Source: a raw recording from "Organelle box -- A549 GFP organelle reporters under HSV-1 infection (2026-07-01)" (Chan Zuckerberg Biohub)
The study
Live A549 human lung adenocarcinoma cells, each well carrying one GFP-tagged organelle marker, were left uninfected or infected with mCherry-tagged herpes simplex virus 1 (MOI 3) and imaged every 3 h on a spinning-disk confocal.

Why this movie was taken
It is one of 9 uninfected control fields from well A1, to compare with 16 infected fields from well B1; nobody chose it for what it shows. Top left: GFP-NPM1, a nucleolus marker (maximum projection that may not span the cells' whole depth). Top right: label-free phase, one plane. Bottom left: the mCherry channel, which reports the virus by filling infected cells, one plane; no virus was added here. Bottom right: Hoechst (DNA), one plane. 0.351 µm per pixel. Seven frames, at 0, 3, 6, 9, 12, 15 and 18 h after virus was added to the infected wells; cells can move, divide or detach unseen between frames. Fluorescence is reduced in size, with gamma 0.7 and fixed contrast; the brightest parts can saturate. Bleaching, drift and focus are not corrected. Fields of one well may overlap and are not independent replicates.

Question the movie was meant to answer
Without virus, do the NPM1 pattern, nuclei, cell shape and cell number change over 18 h, and if so how?

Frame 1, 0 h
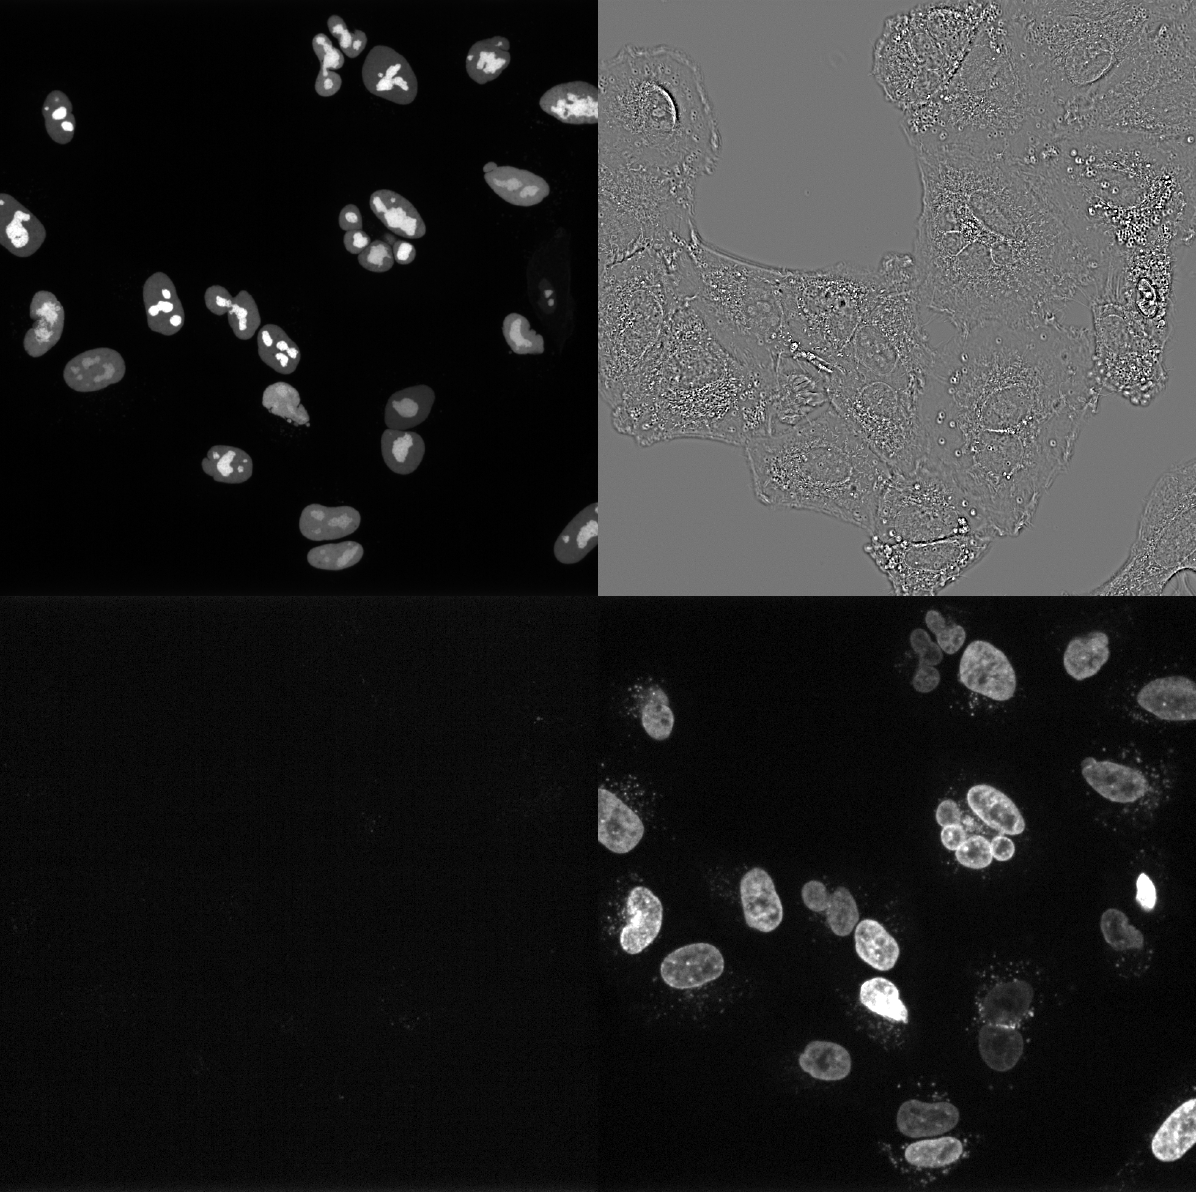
These A549 cells report on their nucleoli through GFP-NPM1. From other work, NPM1 pentamers condense with rRNA and ribosomal proteins into the nucleolus's outer granular component, where ribosomal subunits are assembled, and exchange with a nucleoplasmic pool. Blocking rRNA synthesis can shift NPM1 into the nucleoplasm, and HSV-1 is known to disperse nucleolar proteins as its replication compartments displace chromatin. These uninfected cells show what happens without virus, including any effects of culture, dye and repeated illumination.

At the start, most cells keep NPM1 in one to several bright, often irregular nucleoli over a dimmer nucleoplasm, as expected for active ribosome production. Nucleolar contrast differs between cells, probably partly from unequal GFP-NPM1 expression. The cells are flat and spread in joined islands beside open substrate, and mCherry is essentially dark.

The baseline is not uniform. Several nuclei are lobed, and one cluster has a large nucleus beside smaller ones that hold their own NPM1 bodies, probably the product of earlier faulty chromosome segregation. Closely paired nuclei could be binucleate cells or recent sisters. One cell has a small, intensely Hoechst-stained nucleus, little NPM1 and a granular body, so it is probably dying. Another Hoechst-bright, ragged nucleus has weakly contrasted NPM1, suggesting damage. Such defects therefore do not require virus.

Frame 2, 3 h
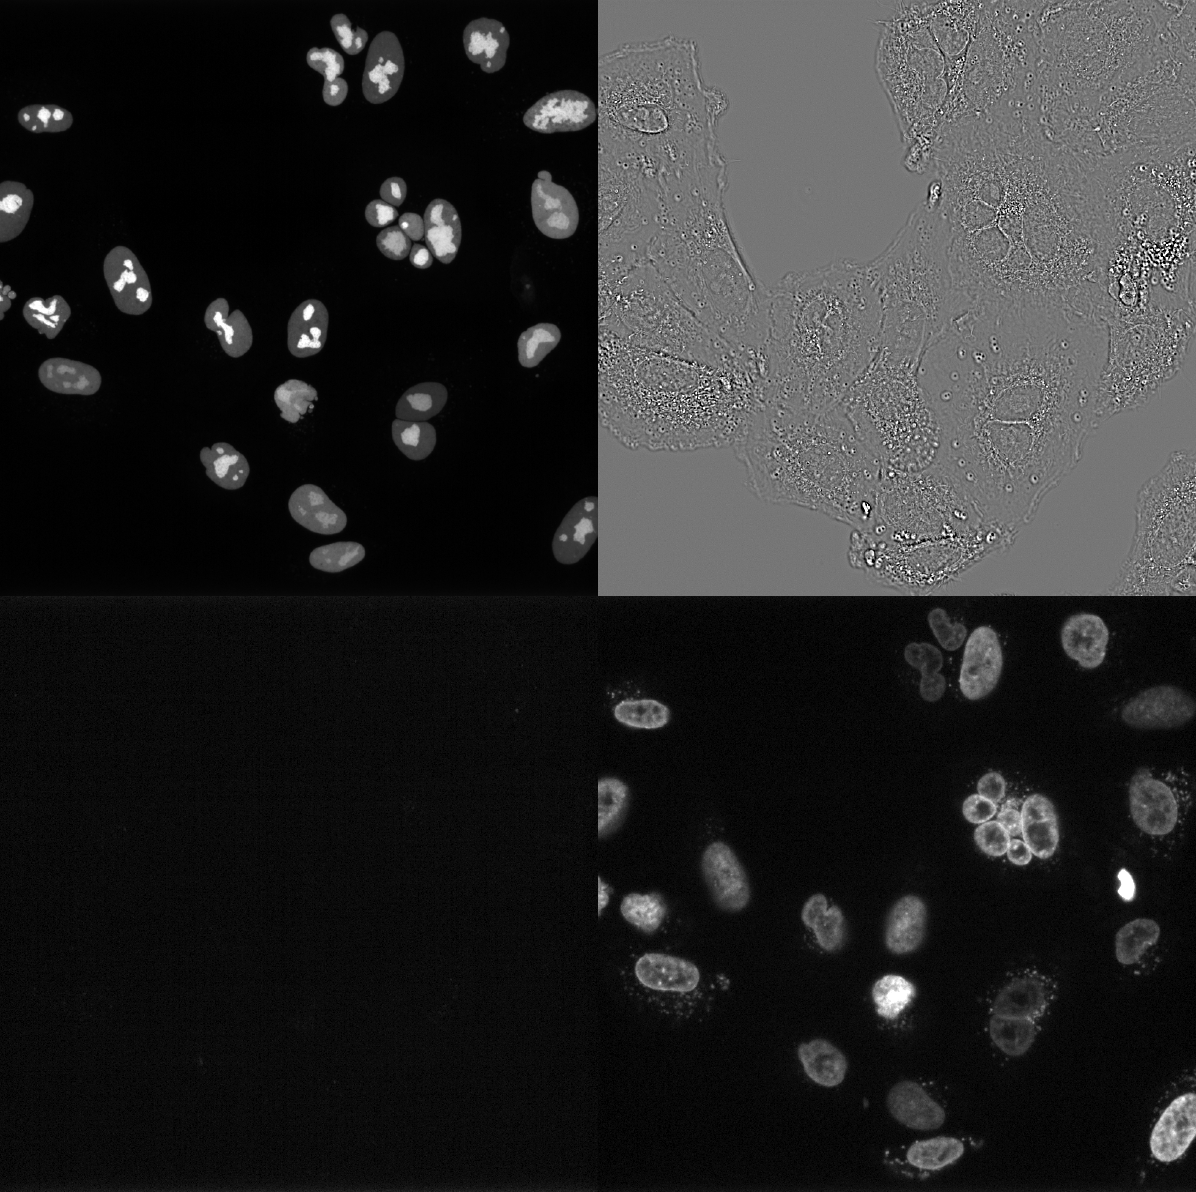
Most of these uninfected cells keep making and holding their nucleoli while they crawl and rearrange. Nuclei shift and turn, and NPM1 bodies change outline, but contrast with the nucleoplasm holds, so there is no general sign of nucleolar stress. mCherry stays dark, and no mitotic figure is visible.

The multinucleated cluster moves as a unit, which supports a single cell. A fifth small nucleus with its own NPM1 body now shows where there was only faint Hoechst before, probably uncovered by rotation. One touching pair travels together within what looks like one cell outline, favouring a binucleate cell. Elsewhere two lobes have folded together; a thread of NPM1 already crossed the narrow neck between them at 0 h and still does, so this is more likely one deeply lobed nucleus than two.

Near one edge, a lobed nucleus now looks compact, with bright NPM1 ribbons, and a fragmented nucleus appears beside it. They could be daughters of an unseen division, but migration or reshaping fits too.

The probably dying cell keeps its condensed DNA while its NPM1 fades almost completely. The ragged nucleus has rounded and still lacks sharp nucleoli, consistent with continuing damage.

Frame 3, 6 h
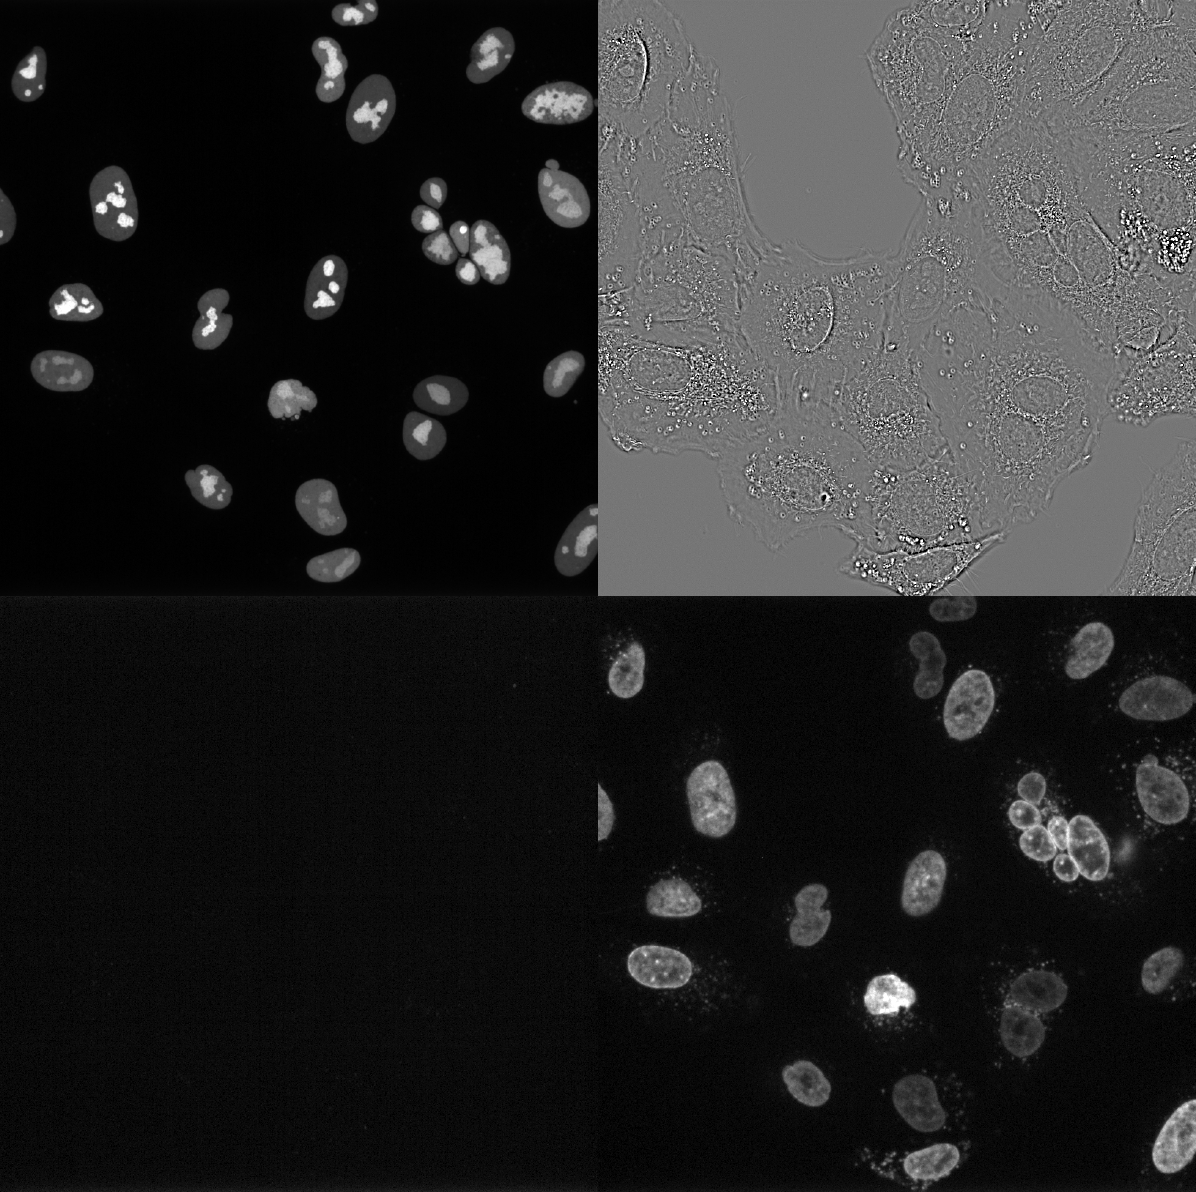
Ribosome production probably continues through 6 h: most cells keep bright, sharply bounded NPM1 bodies while they crawl and turn their nuclei. mCherry remains dark, and no mitotic figure is captured.

The nucleus with NPM1 ribbons now has a smoother outline and thicker NPM1 masses. Nucleolar fusion after an unseen division could explain this, but so could rotation, and its fragmented neighbour is no longer identifiable to test the sister idea. All six nuclei of the multinucleated cluster travel together, each keeping its NPM1, while the small ones fan out and deform, probably under cytoskeletal forces. The paired nuclei have separated slightly yet still seem to share one cell outline, so binucleation remains likely.

The dying cell's compact DNA has left only a faint blur nearby, suggesting loss from the focal plane, detachment or breakdown; a granular body persists near the site. The ragged Hoechst-bright nucleus is notched again, but its cell appears still spread, favouring a lasting nuclear defect over rapid death.

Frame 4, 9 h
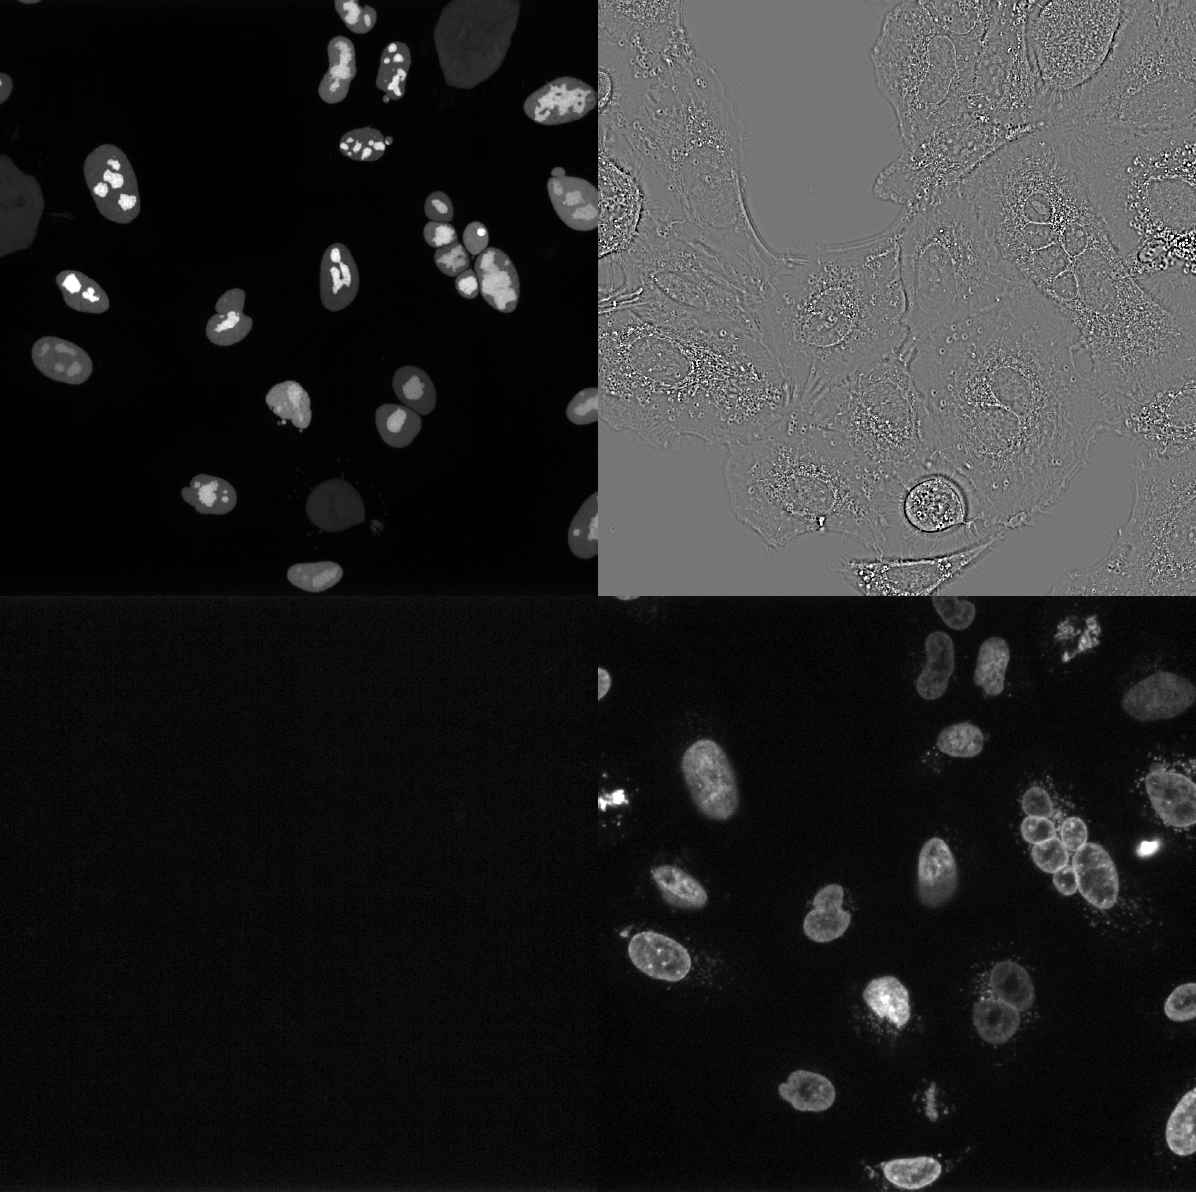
Several cells have entered or passed through division since 6 h, so NPM1 is redistributing without virus. In three cells, one at the left edge, one among the upper cells and one round cell below, NPM1 now fills the cell body dimly, with condensed chromosomes in place of an interphase nucleus. The lower cell's narrow, plate-like Hoechst figure, from which NPM1 is slightly depleted, suggests metaphase, while the upper cell's irregular clumps fit prometaphase or poor alignment. From other work, CDK1 shuts down rRNA synthesis (PMC4449194) and nucleoli disassemble; once the nuclear envelope opens, NPM1 spreads into the cytoplasm.

A large nucleus in the upper island has been replaced by two smaller ones with many separate NPM1 bodies, probably daughters of an unseen division whose nucleoli reformed and have not yet fused. Each carries a small NPM1-positive bud, perhaps from DNA missegregated in the same division.

Non-dividing cells, including the multinucleated one, keep their nucleoli, and mCherry stays dark. A compact Hoechst-bright body reappears near the dying cell's blur, so its DNA had probably left focus rather than broken down.

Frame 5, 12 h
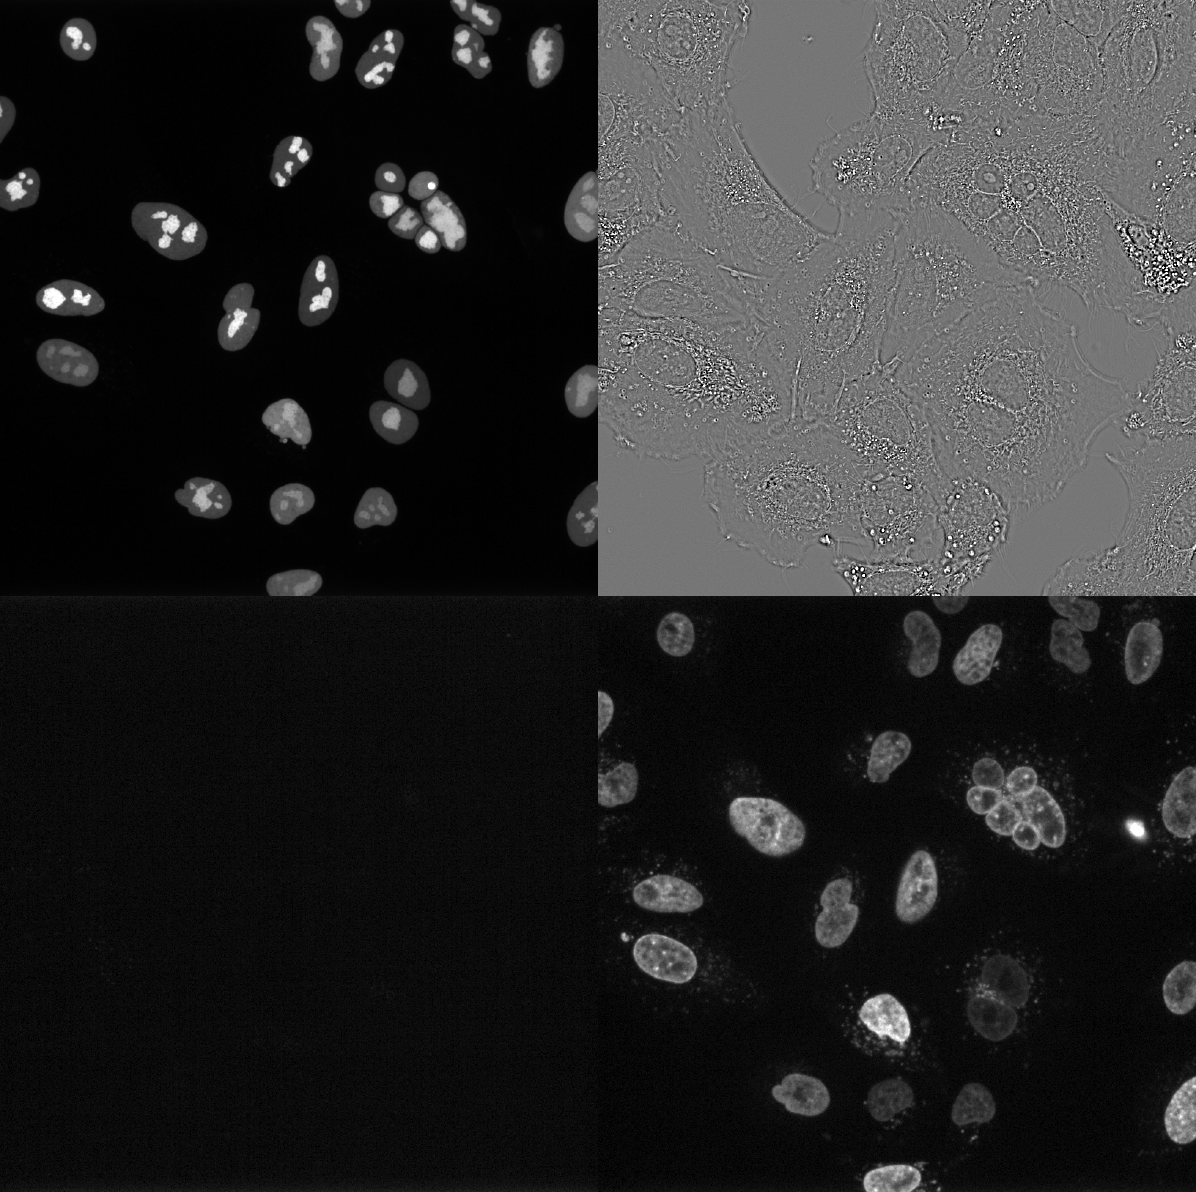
All three dividing cells appear to have left mitosis, and their nucleoli are rebuilding. The lower round cell has become two neighbouring, respread cells. Each nucleus has several modestly contrasted NPM1 bodies, so NPM1 was re-imported and condensed within 3 h, probably as rRNA synthesis resumed. At the left edge an interphase nucleus with bright NPM1 bodies replaces the mitotic figure; its sister is not clear.

Where the upper cell had irregular chromosome clumps, two closely set, lobed nuclei now hold NPM1. This supports poor alignment and missegregation; whether cytokinesis finished is unclear.

The earlier probable daughters have moved apart, their nuclei have grown by roughly 15%, and they carry fewer, larger NPM1 bodies, consistent with early interphase growth and nucleolar fusion. Neither has a separate bud now, though one keeps a small lobe at its end.

The multinucleated cell keeps all six nuclei, and the paired nuclei remain together, strengthening binucleation. The ragged nucleus changes little, while the condensed DNA lies by a compact granular body without visible NPM1, consistent with death. mCherry stays dark.

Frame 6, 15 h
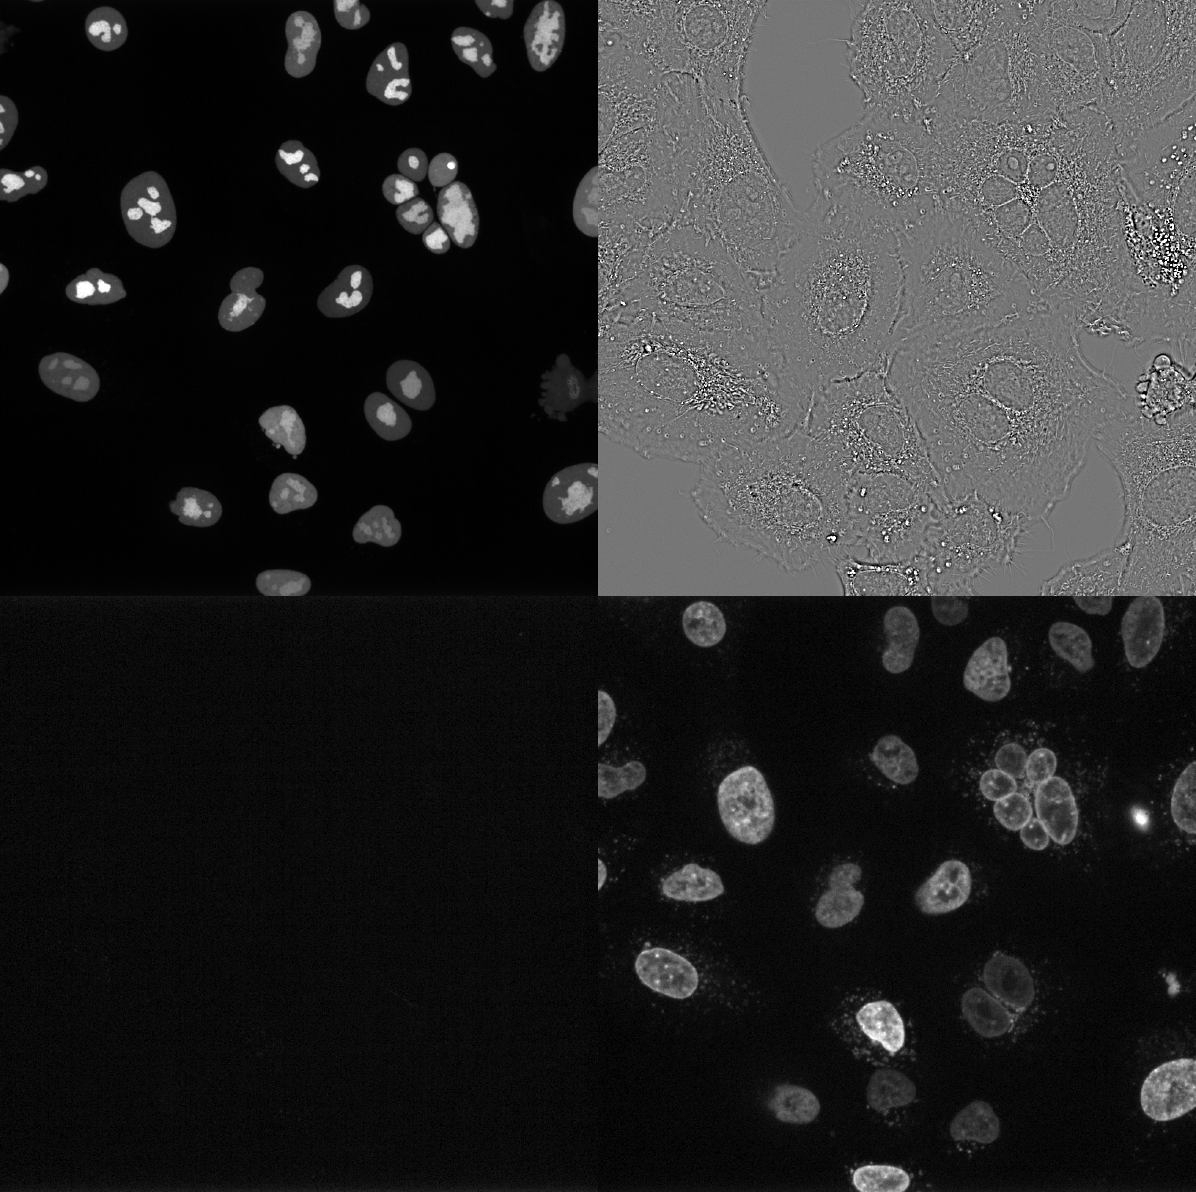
One cell at the right edge is finishing division: its interphase nucleus at 12 h has given way to a rounded, blebbing cell with NPM1 dim in its body but concentrated in fine speckles on the small chromosome mass. Its body narrows toward the edge as if furrowed, so this is probably one half of an anaphase or telophase pair whose sister lies out of view. From other work, B23/NPM1 belongs to the layer that coats mitotic chromosomes (PMC4032110). That coat makes apoptosis unlikely, and the blebs probably reflect cortical tension during cytokinesis.

The upper cell's two nuclei have moved apart, making completed cytokinesis more likely. The lower daughters still show modest NPM1 contrast, so low GFP-NPM1 expression or a large nucleoplasmic pool is likelier than slow reassembly. Two nuclei stand out because their nucleoli are losing NPM1: in the bilobed nucleus the brightest NPM1 has fallen by about a quarter since 12 h and fragmented, and in the elongated upper nucleus it has fallen by about a fifth. Most others change by about 10% or less, which argues against bleaching; early disassembly, stress or rotation could explain it.

The multinucleated cell's six nuclei still ring a granular centre. The phase-visible strands radiating from it have been present since 0 h and follow the gaps between nuclei, so they are probably cytoplasm squeezed between nuclear envelopes. Other nucleoli persist, the ragged nucleus remains, and mCherry stays dark.

